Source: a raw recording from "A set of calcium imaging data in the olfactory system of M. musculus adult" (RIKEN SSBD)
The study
The authors use in vivo two-photon GCaMP imaging at several stages of the adult mouse olfactory system (sensory neuron cell bodies, their axon terminals in glomeruli, mitral/tufted cells) to compare activity during nasal airflow and during odors.

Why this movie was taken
It is trial 1 at airflow rate 300 (probably mL/min) in field posterior2, one of repeated trials at rates including 50, 100, 200 and 300, apparently collected to compare airflow strengths in the same field. GCaMP (variant and mouse line not recorded) is in mitral/tufted cell dendrites in olfactory bulb glomeruli. Both panels show the same 509 x 509 µm field, 1.99 µm per pixel. Left: fluorescence in gray, fixed contrast. Right: dF/F against the 0-9 s mean, blurred by 4 µm; black no change, red to yellow to white increase, blue to cyan decrease. 104 frames, 0.429 s apart, 3-frame running mean, 0.0-44.2 s of a 45 s recording. Stimulus times are not recorded; onset near 13 s is only inferred from sampled trials of the series, and the end is unknown. No motion or bleaching correction; single sniffs are not resolved, and fast flicker or banding may be aliasing.

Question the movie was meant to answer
Does nasal airflow at this rate change calcium signals in mitral/tufted dendrites, and if so where, when and in which direction?

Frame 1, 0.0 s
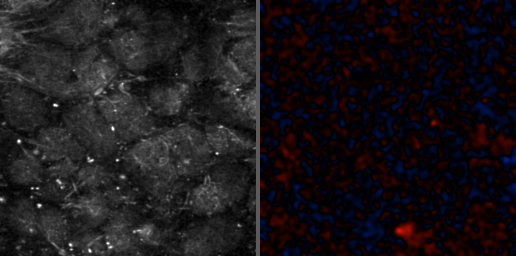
The mitral and tufted cells, the bulb's output neurons, fill this field with the apical dendritic tufts they send into glomeruli. Each rounded patch of GCaMP-labelled neuropil, some 50-100 µm wide, is probably one glomerulus; fine bright processes running across and between patches are probably dendrites, and the darker seams are probably periglomerular cell bodies and vessels. Known from other work: sensory axons expressing one odorant receptor converge on a glomerulus and release glutamate onto these tufts, while periglomerular and short-axon cells inhibit them. Many olfactory sensory neurons also respond to mechanical force, so airflow alone can drive glomeruli, and inhibition could push others below their resting level. The trial asks which tufts airflow moves, and in which direction.

At this point, well before the inferred onset, the tufts are at rest, with only weak, salt-and-pepper deviations that do not follow glomerular outlines and are mostly noise. One small bright tuft among the glomeruli at the field's lower edge is the exception: its calcium stands clearly above its own early average, with a fainter rise in adjacent neuropil. This is probably spontaneous or breathing-linked input, though slight tissue movement could mimic it at such a bright structure. Because the baseline includes this frame, near-zero change means typical early activity, not silence.

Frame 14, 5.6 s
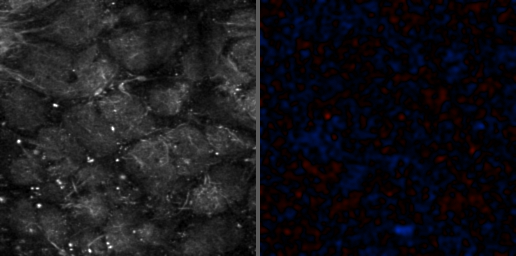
The small tuft near the lower edge switches from an active to a quieter state, with no airflow yet thought to be present. Its calcium stays raised until about 2.6 s, falls below its own average by 3.9 s and remains low at 5.6 s, and its resting fluorescence dims to match. Since the baseline averages in the bright phase, this dip is probably a return to rest rather than inhibition. A burst of spontaneous or breathing-driven sensory input that ended, letting calcium be cleared within about a second, would fit. Neighbouring fine processes stay sharp and in place, which weakens the earlier idea that tissue movement caused the signal.

A second glomerulus, about 250 µm away, brightens weakly around 0.9-1.7 s and falls slightly below baseline by 2.6 s, while the first tuft is still active. The two are therefore not locked together, which argues for separate, local inputs. The other tufts show only weak fluctuations, so any airflow response must exceed this glomerulus-specific background activity.

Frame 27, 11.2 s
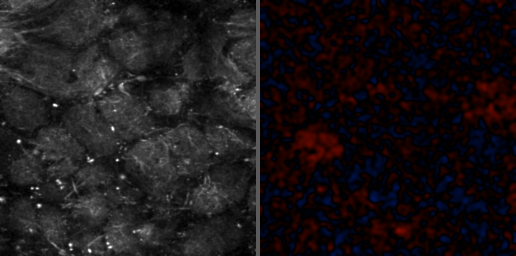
Glomeruli keep switching on and off one by one, which suggests that spontaneous or breathing-linked input, still before the inferred airflow onset, reaches each set of tufts separately. The small tuft near the lower edge stays below its average through 7.3 s, is near baseline at 8.6 s and rises again from 9.4 to 11.2 s. This second active phase supports reading its earlier dip as a pause between bouts. A compact glomerulus right of centre is raised at 9.4-10.3 s and fades by 11.2 s.

The clearest new event is in a glomerulus in the left-middle field, probably the one that brightened weakly early on. It sits slightly low at 5.6-6.4 s, hovers near baseline, then its whole tuft brightens between 10.3 and 11.2 s, filling the glomerular outline. A glomerulus at the right edge rises more weakly with it. Shared breathing drive could link the two, and because onset is only inferred, early airflow cannot be excluded; but most neighbours stay near baseline, so this is not a field-wide response.

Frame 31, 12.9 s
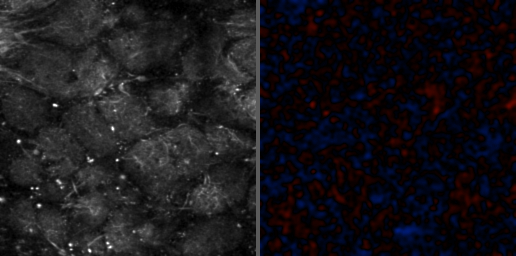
The left-middle glomerulus ends its active bout, which makes this look like one more brief, self-limited burst rather than the start of a sustained airflow response. Calcium across its tuft is highest around 11.6 s, remains raised at 12.0 s, is back near baseline by 12.4 s and sits slightly below it at 12.9 s. The right-edge glomerulus stays active until 12.0 s and then also fades, apart from a small spot at the margin. Their matching rise and fall strengthens the case for a shared drive, perhaps breathing, though one coincidence cannot establish it.

The small lower-edge tuft switches off earlier: it is near baseline by 11.6 s and clearly low from 12.0 s, repeating its earlier pause. Loss of sensory input followed by calcium clearance would explain these falls, but local inhibition could contribute. Meanwhile the compact glomerulus right of centre and a filamentous tuft at lower right rise only weakly, so no field-wide airflow response is visible by 12.9 s.

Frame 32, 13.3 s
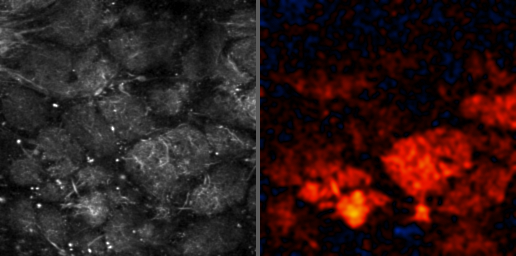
Many glomeruli now switch on together, the first response in this trial that looks driven by a common stimulus. Within about one frame, mitral/tufted calcium rises most in a glomerulus at lower left (about 50% above baseline), then in a small tuft just below the large central glomerulus, in that large glomerulus itself (about 27%) and in the right-edge glomerulus. The signal fills glomerular outlines, and their dendrites brighten without shifting, so tissue movement is unlikely.

This timing fits the inferred airflow onset. Synchronous glutamate release from sensory axons probably depolarises the tufts, though mechanical drive cannot be separated from trace odour or a deeper breath. Frame averaging blurs the exact start.

The response cannot yet be called selective. It grades smoothly from nothing in the upper field to strongest in the lower field, the order in which a scan would read the rows, so input probably arrived partway through a scan. The upper tufts, and the left-middle glomerulus that burst alone earlier, may simply have been sampled too early. The right-edge glomerulus is slightly ahead of others at its level, a better hint of real differences in input. The small lower-edge tuft remains low, but its dip began earlier, so it is not evidence of airflow-evoked inhibition.

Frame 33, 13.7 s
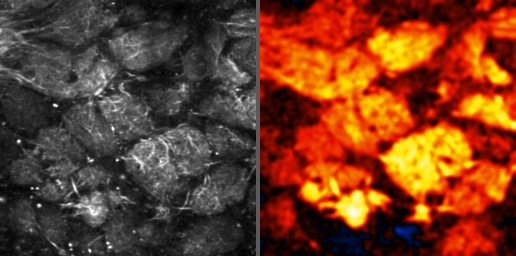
Airflow-timed input now recruits most glomeruli in the field. Those active at 13.3 s, the lower-left, large central and right-edge glomeruli, climb further, while tufts across the upper field go from baseline to 50-70% above it within one frame. The left-middle glomerulus that burst alone before onset joins too, rising by about a third. The apparent delay of the upper field is mostly the order in which rows are read: in repeat trials of this field, where onset falls at another moment of the scan, upper tufts already rise in the first responding frame. The right-edge glomerulus was slightly ahead of others at its level, so small real differences in input strength or latency may remain.

Calcium fills whole tufts up to their borders while most seams stay low, and dendrites brighten in place. This fits sensory axons releasing glutamate glomerulus by glomerulus, perhaps reinforced by excitation among tufts sharing a glomerulus.

Amplitudes still differ, and a dim glomerulus at the left edge barely changes. The small lower-edge tuft stays low, and neuropil beside it dips weakly; lateral inhibition is possible, but the tuft's earlier pauses leave this unproven.

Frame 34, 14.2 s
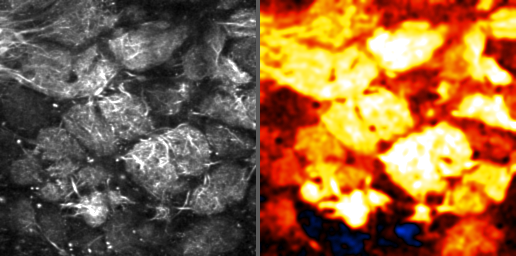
The airflow-timed excitation is probably already at full strength in nearly every recruited glomerulus, although calcium still appears to climb, most in the central complex, the upper-field glomeruli and the right-edge glomerulus. The upper-middle glomerulus gains about as much fluorescence in this step as in the one before, which is how a three-frame average shows a sudden jump. Sensory axons therefore probably recruited these tufts within about one scan, some 0.4 s, rather than in a growing ramp. Seams between glomeruli rise modestly too, perhaps from thin dendrites or out-of-focus fluorescence, whereas small round gaps within tufts stay low, as unlabelled cell bodies or vessels would.

Recruitment remains graded. The dim left-edge glomerulus reaches only about 11%, and a dim tuft in the upper right rises less than its neighbours. The left-middle glomerulus is now raised by more than 60%.

Along the lower edge, calcium begins to dip in dim neuropil beneath the strongly active lower-left glomerulus, and the small lower-edge tuft falls past its earlier quiet level, from about 8% to 12% below average. A dip that deepens as neighbours activate fits lateral inhibition by periglomerular or short-axon cells, or loss of tonic sensory input; the frames cannot separate them.

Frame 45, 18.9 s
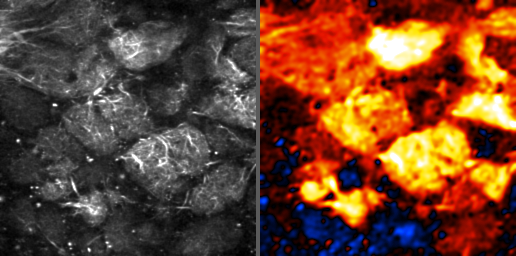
The airflow-timed response peaks near 14.6-15.0 s, then splits into sustained, fading and suppressed glomeruli. At 18.9 s the upper-middle, large central and right-edge glomeruli keep about 60% of their peak fluorescence rise. Calcium clears within about a second in this field's earlier bursts, so their tufts are probably still being driven. The broad upper-left tufts keep only about 30%, which could reflect adapting sensory axons, presynaptic inhibition of glutamate release or weaker input; repeat trials show the same split.

Some weakly excited tufts reverse sign. A small glomerulus just above the lower-left one and another near the left edge fall below baseline by about 16.5 s, and one beside the large central glomerulus follows near 17 s. The edge-side tuft beside the lower-left responder dips without first being excited. The small lower-edge tuft reaches about 20% below average, more than twice as deep as any dip before onset, so airflow probably suppresses it after all.

This staggered, glomerulus-shaped suppression beside active tufts cannot be uniform bleaching. Lateral inhibition outlasting brief excitation would fit, but so would withdrawn tonic input: during odours, suppressed mitral/tufted calcium is nearly always matched by less glutamate reaching the tufts (PMC8059884).

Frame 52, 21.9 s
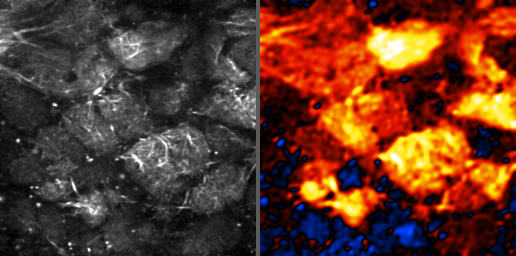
The sustained glomeruli rise and fall together on top of a slow decline, so they still share one drive. Calcium in the large central, upper-middle, right-edge and lower-left glomeruli sags until about 19.7-20.2 s, recovers by 21.0-21.9 s and then starts down again in the first two. Repeat trials at this rate sag and recover within about a second of the same times, so the wave is tied to the airflow rather than chance. It may be a faster breathing or delivery rhythm sampled too slowly to resolve. The slower loss suggests continuing input that is weakening, probably through sensory adaptation or presynaptic inhibition.

The glomerulus just up-left of the large central one is now clearly split: its right lobe fades, most by 21.9 s, while its left lobe stays much higher. The step between them suggests two adjoining glomeruli with different sensory inputs, though subcompartments of one are possible. Uniform bleaching would not separate them. The compact glomerulus right of centre and the dim tuft at the lower right corner return nearly to baseline.

Suppression persists along the lower edge and in the small glomerulus above the lower-left one. The suppressed glomerulus beside the large central one dips deepest around 20.6 s, then partly recovers, which steady bleaching cannot explain.

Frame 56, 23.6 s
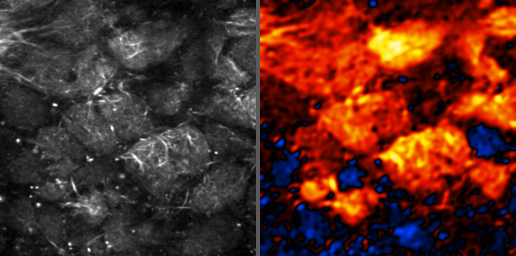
The sustained glomeruli lose excitation together, suggesting their shared drive is weakening or ending. They slide through 22.7 s, pause near 23.2 s, with the upper-middle glomerulus and the left lobe of the split pair even recovering slightly, and then fall in one step by 23.6 s in the large central, upper-middle, right-edge and lower-left glomeruli and the left lobe. The slide resembles the earlier shared sag, but the step about 10 s after onset, which repeat trials show at the same time, fits airflow stopping, with calcium being cleared as sensory glutamate release falls. Frame averaging softens the drop, and all these tufts are still above baseline. The broad upper-left tufts and the right lobe, already faded, change less, so uniform bleaching is unlikely.

The suppressed glomerulus beside the large central one reverses its partial recovery, its dip deepening from 22.7 s until it fills the tuft by 23.6 s, and the suppressed glomerulus near the left edge dips further. Their active neighbours are weakening, so stronger inhibition driven by them is a less simple explanation; fading excitation may be unmasking slower inhibition. In the same frame the dim left-edge glomerulus and neuropil along the lower edge begin to rise, the first tufts to gain calcium as the others lose it.

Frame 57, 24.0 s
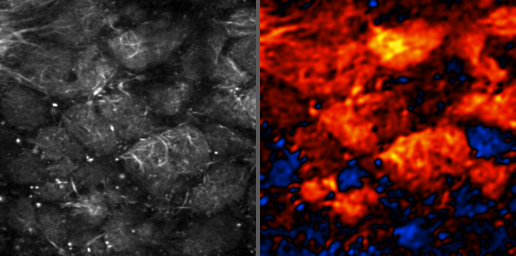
The drive that excited these glomeruli keeps fading, and the fall now reaches more of the field. Calcium drops again in the upper-middle, large central, right-edge and lower-left glomeruli and in the left lobe of the split pair. The broad upper-left tufts, nearly stable a frame ago, now weaken too, and the right lobe comes close to baseline. A second consecutive shared drop makes a one-frame fluctuation less likely, and repeat trials of this field fall at the same time, which favours the end of airflow over a weaker breath. Frame averaging stretches the decline.

Suppression grows in some tufts as excitation falls. The glomeruli beside the large central one and near the left edge dip more fully, and part of the filamentous lower-right tuft moves below baseline while its upper part stays raised. Slow inhibition unmasked by fading excitation would fit, as would reduced tonic input.

Other tufts already move the opposite way. The dim glomerulus at the left edge, barely excited during airflow, climbs to about 11%, and two tufts toward the lower-left corner and neuropil along the lower edge regain calcium, the edge-side one coming back from its dip. Loss of excitation and recovery from suppression thus begin nearly together, as one switch in drive would produce.

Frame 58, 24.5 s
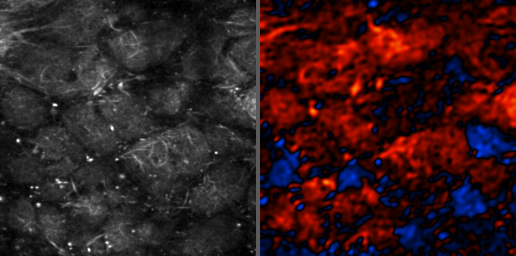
The shared excitation collapses in this interval, its steepest fall so far. Calcium drops sharply across the upper-middle, large central and lower-left glomeruli and the upper-right tufts, leaving them only modestly above baseline. A third consecutive shared fall, at the same time as in repeat trials, makes the end of airflow much more likely than a brief lull, with clearance now outpacing glutamate input.

Some tufts move the other way. The dim left-edge glomerulus, which airflow barely excited, brightens across its outline to about 17%, above its airflow response. The suppressed edge-side tuft beside the lower-left responder crosses from baseline to about 18% above it, and neuropil along the lower edge also rises. These gains, just as the common drive ends, suggest release from inhibition or returning tonic input, and argue against bleaching as the cause of the earlier dips. The right-edge signal has shrunk to its outermost part, which stops falling while the inner part collapses, so two adjoining glomeruli may meet there. The left-middle glomerulus, which burst before onset, is still fading.

Suppression elsewhere persists: the glomerulus beside the large central one stays low, and the dip in the filamentous lower-right tuft deepens into a compact patch, consistent with slower inhibition outlasting excitation.

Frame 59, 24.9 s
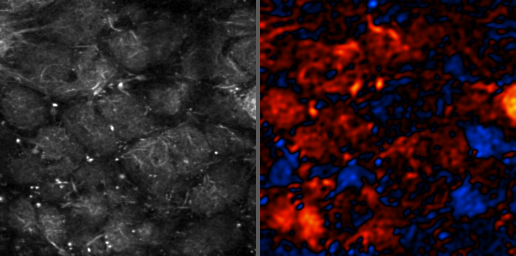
The shared excitation is almost gone, and a different set of glomeruli becomes active in its place. Calcium keeps falling in the upper-middle and large central glomeruli and the upper-right tufts, leaving weak, patchy signal that probably reflects residual calcium being cleared after glutamate input fell. The right lobe of the split pair now dips slightly below baseline, so inhibition may be outlasting its excitation, although slow bleaching could contribute at this amplitude.

Against this decline, the outermost right-edge tuft brightens strongly while the inner right-edge glomerulus continues to fade. The edge-side lower-left tuft, which was suppressed during airflow, doubles to about 40% above baseline, while its neighbour, the strong early responder, reaches baseline. The dim left-edge glomerulus stays raised, and the left-middle one stops falling. Bleaching or simple clearance cannot produce these rises. The same tufts rise at this moment in repeat trials, so the end of airflow probably triggers them; rebound from inhibition or restored sensory input would fit, whereas a chance breathing-linked burst is unlikely.

The glomeruli beside the large central one and at lower right stay suppressed, so any release from inhibition is local.

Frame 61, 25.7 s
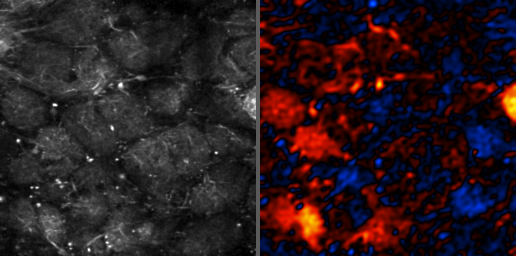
The field now shifts from the decay of the airflow response to a wave of activity in glomeruli that airflow had suppressed, or whose excitation had faded. The left-middle glomerulus, the one that burst alone before onset and had faded to near baseline, brightens step by step across its outline to about 24%. The edge-side lower-left tuft reaches about 60%, the outermost right-edge tuft peaks near 70%, and the dim left-edge glomerulus holds near 20%. Neuropil along the lower edge strengthens too. This build-up over about a second is too slow and too local for clearance or bleaching. The tufts also start in turn, the edge-side one well before the left-middle one, so each probably recovers its own input or rebounds from inhibition at its own pace.

The upper-middle and large central glomeruli fade further toward baseline, and the dip in the right lobe of the split pair spreads, so inhibition or reduced tonic input may be outlasting its excitation. Suppression is easing in the glomerulus near the left edge and beside the large central one, but persists at lower right. A thin process above the right lobe also brightens along its length. Repeat trials show the same brightening, so it is either a dendrite becoming active or a reproducible small tissue shift after airflow.

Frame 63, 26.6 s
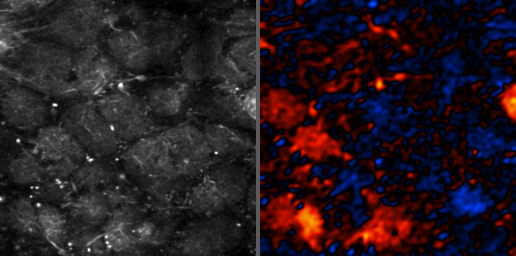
The field settles into a patchy state: most glomeruli driven by the airflow lie near or below baseline, while a few local groups stay active. Along the lower edge, calcium spreads through the glomerular neuropil until it fills a broad tuft around a small dark gap, probably a cell body or vessel. The small lower-edge tuft beside it has reversed fully, from more than 20% below average during airflow to about 17% above it. Both were suppressed during the response, so release from inhibition, rebound or returning sensory input could drive them.

The other active tufts have stopped building. The outermost right-edge tuft and the dim left-edge glomerulus weaken, the edge-side lower-left tuft eases slightly and the left-middle glomerulus holds. Their different time courses suggest that each follows its own local recovery, and because repeat trials reproduce them, chance breathing-linked bursts are a poor explanation. The broad upper-left tufts keep losing their remaining calcium.

The shallow dip widens through the right lobe of the split pair and nearby neuropil, consistent with lingering inhibition or reduced tonic input, although slow bleaching could contribute. Beside the large central glomerulus suppression keeps lifting, yet it persists at lower right, so recovery is local. The thin processes remain bright in place without further growth.

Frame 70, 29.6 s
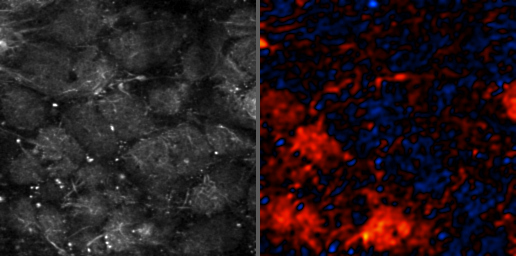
The system is relaxing toward its resting state, with suppression and excitation both receding, but a few glomeruli stay active. The filamentous lower-right tuft loses its compact dip, which weakens steadily from about 27.5 s into faint patches, and the suppressed glomerulus above the lower-left one reaches baseline near 29 s. These recoveries favour fading inhibition or returning tonic input, since bleaching would not reverse. The shallow dip around the right lobe and large central glomerulus only becomes patchier, so recovery is uneven.

The edge-side lower-left tuft declines steadily, from about 45% to 20% above baseline, and the broad upper-left tufts reach baseline. The outermost right-edge tuft drops by 27.5 s and then levels off, while the dim left-edge glomerulus stays nearly flat at 12-16%. In contrast, the broad lower-edge tuft strengthens until about 27.5 s and then holds, the small tuft beside it keeps climbing to about 25%, and the left-middle glomerulus barely changes. Activity lasting over 3 s outlives the roughly one-second clearance, so it probably needs continuing sensory input or prolonged excitability after inhibition, rather than one brief rebound. Repeat trials show the same slow wave, so airflow leaves it behind reproducibly.

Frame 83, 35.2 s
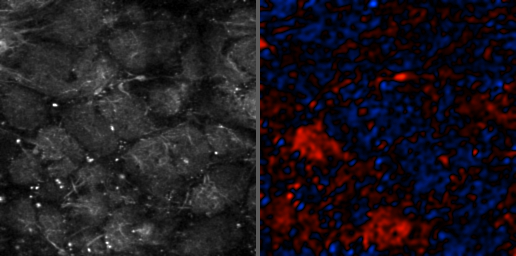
The late wave of activity after the airflow response now winds down, leaving the left-middle glomerulus and part of the lower edge as the last clearly raised tufts. Calcium declines in the edge-side lower-left tuft, the dim left-edge glomerulus and the broad lower-edge tuft; the first two approach baseline by about 34 s, while the lower-edge tuft remains moderately raised. These falls take several seconds, longer than simple clearance, so sensory input or post-inhibitory excitability is probably waning gradually. The right-edge signal also weakens, becoming diffuse across neighbouring neuropil.

The left-middle glomerulus behaves differently: it eases until about 33.5 s, brightens briefly across its whole outline near 34.3 s, then slips back by 35.2 s, still 12-13% above baseline. A short renewed rise resembles its burst before airflow and suggests fresh input, perhaps breathing-linked, on top of the decaying wave.

A shallow dip persists around the right lobe and large central glomerulus and appears in the upper-left tufts by 35.2 s. Lingering inhibition remains possible, but this wider spread makes slow bleaching or drift more plausible. Brightening along the thin process shrinks toward a persistent spot; a small tissue shift could hold it there, though lasting dendritic activity is not excluded.

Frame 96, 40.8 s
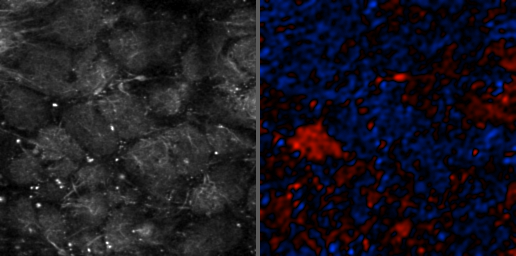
The field is mostly back to glomerulus-by-glomerulus background activity, with one tuft still holding its own excitation. Calcium in the left-middle glomerulus sags around 36.9 s, rises sharply to fill the tuft at about 38.6 s, near 27% above baseline, then eases back to roughly 14% by 40.8 s. This second, larger bout argues further for renewed input, perhaps breathing-linked as before airflow, over one decaying rebound, although the tuft has not yet returned to rest between bouts.

The right-edge glomerulus rises from 36.0 to 37.8 s, falls by 39.1 s and returns weakly, while an upper-right tuft brightens mainly at 36.0-36.5 s. Their different timing from the left-middle tuft favours separate inputs over a shared stimulus. The broad lower-edge tuft falls to about 7% by 36.9 s, so its late excitation is ending; within that region, the small bright tuft reaches baseline, then stands out again by 40.8 s, resembling its bouts before airflow.

The shallow dip now covers much of the upper and central field without following single glomeruli. Slow bleaching or a slight focus drift explains this more simply than lingering inhibition.

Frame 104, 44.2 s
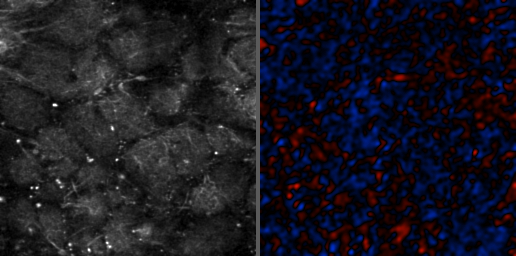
The last sustained glomerulus switches off, returning the field to near-resting activity. Calcium in the left-middle glomerulus eases from about 41.6 s, thins by 42.9 s and is only patchy by 43.8-44.2 s. This fall over two to three seconds is slower than the end of its burst before airflow, so its input probably waned rather than stopped at once; its long activity was reversible rather than a lasting change in excitability.

A small upper-right tuft rises weakly from 41.2 s to 43.3 s and then fades, while the small lower-edge tuft remains active and only weakens at the end. Their separate timing again favours local, perhaps breathing-linked inputs.

The shallow dip in the upper field partly lifts by 43.8 s, which bleaching alone cannot explain; slight tissue or focus drift fits better, as bright puncta show adjacent rises and falls. Overall, the trial suggests that airflow excites most glomeruli for about 10 s and suppresses some, and that its end activates a partly different set for several seconds more. Repeat trials reproduce this sequence, so it follows the stimulus, but mechanical drive, breathing and trace odour remain unseparated.

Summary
Sensory axons expressing one odorant receptor converge on one glomerulus and excite mitral/tufted dendrites there, while local interneurons can inhibit them. Before about 13 s, individual glomeruli burst separately, probably from spontaneous or breathing-linked input. At 13.3-13.7 s most tufts switch on almost together, probably within one scan; the averaged signal peaks near 15 s. The upper-middle, large central and right-edge glomeruli stay high, rising and sagging together, the upper-left tufts fade earlier, and several weakly excited tufts fall below baseline from about 16 s. Shared excitation steps down at 23.6 s and collapses by 24.5-24.9 s, probably because airflow ends. As it falls, another set rises: the dim left-edge glomerulus, the edge-side lower-left tuft, the outermost right-edge tuft and the lower edge, then the left-middle glomerulus, which had burst alone before onset. Most of this wave wanes by about 37 s; the left-middle glomerulus bursts again near 38.6 s and fades by 44 s.

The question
Yes, within limits. Calcium changes at the inferred airflow onset: most glomeruli are excited, strongest in the large central, upper-middle, right-edge and central lower-left ones (13.3-15 s; see 13.7 s). Decreases are local, clearest at 23.6 s beside the large central glomerulus, above the lower-left one and along the lower edge. The small lower-edge tuft was already quiet at onset but sinks to more than twice its earlier dip, so it too is probably suppressed. Three repeats at this rate show the same onset, collapse near 24 s and later rises, so these follow the stimulus and airflow probably lasts about 10 s. The cause is less clear: stimulus times, breathing and a no-airflow control are missing. One rate cannot show dependence on strength; in single trials at 100 and 50, the same field is excited at first, but the large central glomerulus nears baseline within about 4 s.

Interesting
1. Airflow's end activates a partly different set of tufts. The small lower-edge and edge-side lower-left tufts are low at 23.6 s but raised at 26.6 s. This could be post-inhibitory rebound or restored sensory input; its recurrence at the same time in repeats makes chance bursts unlikely. The reversal is clear, its mechanism uncertain. Record breathing, then block GABA receptors locally.

2. Suppression can follow excitation within a glomerulus. The one above the lower-left responder reverses by about 16.5 s; the lower-right tuft dips only as drive ends. Inhibition slower than excitation, or lost tonic input, could explain both. During odours, suppressed mitral/tufted calcium is nearly always matched by less glutamate signal on the tufts (PMC8059884), which favours lost input. I am confident in the sequence, since bleaching cannot explain the later recovery. Image axon terminals and tufts together: unchanged axonal calcium would favour postsynaptic inhibition.

3. Glomeruli sustain their responses differently. At 21 s the upper-middle, large central and right-edge ones keep about 50-60% of their peak, the upper-left tufts about 25%. Three repeats show the same ranking, so it belongs to the glomeruli rather than to one trial. Receptor-specific adaptation or presynaptic inhibition could cause it. Compare rates, image glutamate release, and block presynaptic GABA-B receptors.

